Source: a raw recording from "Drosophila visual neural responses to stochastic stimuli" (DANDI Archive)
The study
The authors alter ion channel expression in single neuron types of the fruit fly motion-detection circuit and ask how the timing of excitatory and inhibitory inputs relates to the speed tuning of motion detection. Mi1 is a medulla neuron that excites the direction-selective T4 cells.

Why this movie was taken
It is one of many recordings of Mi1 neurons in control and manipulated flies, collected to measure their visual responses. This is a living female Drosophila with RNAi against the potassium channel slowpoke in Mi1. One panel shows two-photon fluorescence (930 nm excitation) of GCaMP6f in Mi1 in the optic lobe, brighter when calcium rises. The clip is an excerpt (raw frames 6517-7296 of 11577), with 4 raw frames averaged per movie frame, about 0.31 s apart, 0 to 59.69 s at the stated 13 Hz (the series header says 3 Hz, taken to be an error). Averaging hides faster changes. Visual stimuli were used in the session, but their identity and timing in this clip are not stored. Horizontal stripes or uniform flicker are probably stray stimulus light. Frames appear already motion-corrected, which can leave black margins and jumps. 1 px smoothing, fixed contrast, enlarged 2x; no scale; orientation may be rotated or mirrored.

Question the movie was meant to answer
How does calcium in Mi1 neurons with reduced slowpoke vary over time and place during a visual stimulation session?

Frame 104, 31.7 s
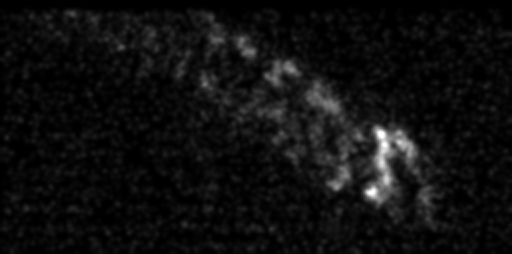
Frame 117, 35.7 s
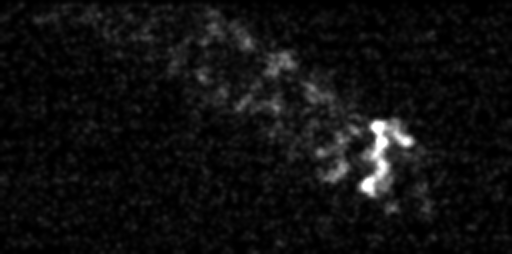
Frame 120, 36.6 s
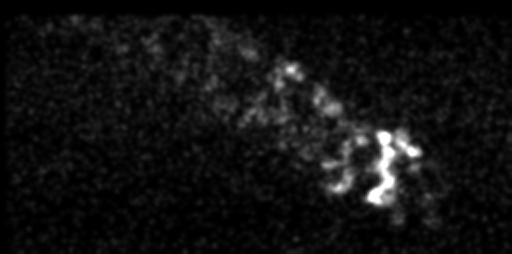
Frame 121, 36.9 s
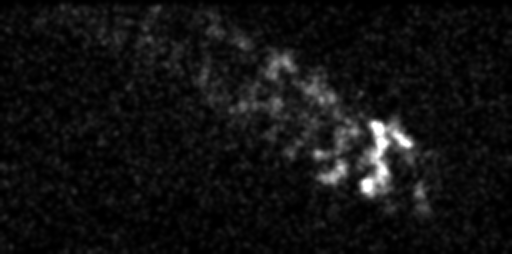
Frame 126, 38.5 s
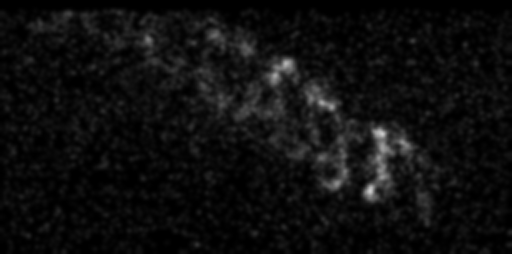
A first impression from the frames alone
Calcium plateau of almost four seconds in one Mi1 column, then a fall within about 1.3 s. Seen: the axon and both ends step up at 33.5 s, stay near their maximum to 37.2 s through two brain shifts in opposite directions, then dim stepwise by 38.5 s. Earlier peaks (1.8, 19.7, 26.5, 30.5 s) were much shorter, so the duration is new rather than the height. Known: Mi1 calcium can hold a plateau while light stays on, and BK channels normally help repolarise a depolarised, calcium-loaded cell. Inference: either lasting light at this point, or a depolarised state that outlasts its input because slowpoke is reduced. Only the second would be new, and this movie cannot choose between them.

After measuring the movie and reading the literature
One Mi1 column stays bright for seven seconds
In one minute of film of a fly with a reduced potassium channel, one visual neuron's terminal once stayed bright for about seven seconds and then dimmed no more slowly than after its shorter responses; what kept it bright cannot be told without the stimulus record.

The decisive test, lining the event up with the light at that point in the visual field, cannot be run: the stimulus record is not stored. The cause therefore stays open.

What is seen is one event in one Mi1 arbor of one fly with reduced slowpoke. Its four parts rise and fall together (r 0.95-0.97), 0 of 13 other regions is comparably raised, and image shift explains 9% of the signal. It persists in pixels that never reach the display maximum. It is a real signal of one column.

The description needs correcting. Calcium jumps at about 30.2 s, not 33.5 s, and stays raised for about seven seconds, with a step at 33.5 s and a dip at 35.4 s, before falling between 37.2 and 38.5 s. Averaging four frames could merge a train of brief responses into this hold, and clipping flattens its top. The excerpt shows only 780 of 11577 raw frames, so rarity in the whole session is unknown. Surrogate traces match its length in 6-56% of cases.

Stray-light stripes give a 10.0 s clock in six of six movies. Seven of 15 regions here carry significant 10 s power, and many do in four other movies, but 0 of 15 in the control. This arbor is not significantly locked to it (p = 0.08 and 0.27). It averages 70-123 in five stripe epochs and 177 in this one. The fall follows a stripe epoch's end within about a second, a single coincidence, and the rise came before the stripes.

A failure to repolarise might slow the return. The fall (time constant 0.97 s) is not slower than after three shorter events (0.83-1.59 s). That speaks against slow repolarisation, not against a plateau that ends abruptly. Measurements on the other side: after drift removal 0 of 48 regions in five other movies holds this long. The control's longest is 2.2 s, while about 4 s occurs in one other slowpoke and one eag dominant-negative movie. With one control fly, and stimuli unknown, this cannot be assigned to genotype; the two other slowpoke movies also lack such an event.

The nearest paper opened, PMC13211874, shows Mi1 calcium holding a plateau in lasting light and returning at offset. Others describe Mi1 step responses as transient and fast-adapting, which counts against simple steady light. Slowpoke knockdown did not significantly lengthen larval motor bursts. The source paper could not be opened.

Lasting or repeated excitation of one column is the likeliest reading (about 65%, inferred). Circuit or state-dependent activity (15%) and a slowpoke-dependent state (10%) remain. All that is new is one unexplained long event.

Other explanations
(a) Depolarised state outlasting its input because slowpoke is reduced, about 10%. For: genotype; 6.8 s hold seen here and in 0 of 48 ROIs elsewhere, with the control's longest at 2.2 s; 1 of 6 stripe-on epochs behaves unlike the rest. Against: fall not slowed (4 falls compared); 3 shorter events in the same arbor end normally; the 2 other slo movies show no hold as long (0 of 22 ROIs); slo RNAi did not significantly change larval motor burst duration. A normal fall does not exclude a plateau that ends abruptly. No test here shows input ending earlier.
(b) Circuit feedback, state-dependent or spontaneous activity of that column, about 15%. For: poor locking to the clock; 0 of 13 other ROIs raised. Against: no direct evidence; behaviour not recorded.
(c) z-motion, registration, gain or clipping as the whole event, about 3%. Against: shift R2 0.09, only one arbor affected, and present in unclipped pixels. z-motion has no separate marker.
(d) A chance long run of an autocorrelated trace is compatible with the surrogates; this describes the statistics and is not a mechanism.

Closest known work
PMC13211874 (opened in passages) is nearest: GCaMP6f in Mi1; transient then sustained plateau during full-field light and return to baseline at offset; silencing C2 enlarges the ON peak, which then declines slowly. Same cell, indicator and kind of plateau. It differs in known light steps, averages over cells and no slowpoke manipulation. Left as new: only one unexplained 7 s event in one slo RNAi arbor.
PMC3628981 (opened in passages): slo RNAi in larval motor neurons, no significant burst-duration change, with a small long tail; slo mutant bursts shorter.
PMC12672718 (opened in passages): describes Mi1 step responses as transient, which counts against steady light giving a flat plateau.
PMC8967382 (opened in passages): cites fast, strong contrast adaptation in Mi1, also against it.
PMC13643278 (opened): no match for slowpoke or Mi1. PMC7655108 (opened in passages): no slowpoke effect in returned passages. PMC7485980 (opened in passages): Mi1 only as a cell expressing serotonin receptors.
PMC9474608 (source paper): not openable.

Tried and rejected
Background gain or flicker (r = 0.07). Frame shift (R2 0.09). Duplicate frames (minimum difference 7.0). Clipping as cause (present in 524 unclipped pixels). Slower decay: not found in 4 falls. Locking of this arbor to the 10 s clock: not significant, so my first wording, a response tied to the stimulus period, is withdrawn. Long holds in the control: removed by detrending, so my first statement that they occur in every movie is withdrawn. Exceptional duration against surrogates: not established. Genotype comparison: one control fly and differing fields and layers, so descriptive only. A check failed on a software option and was repeated.

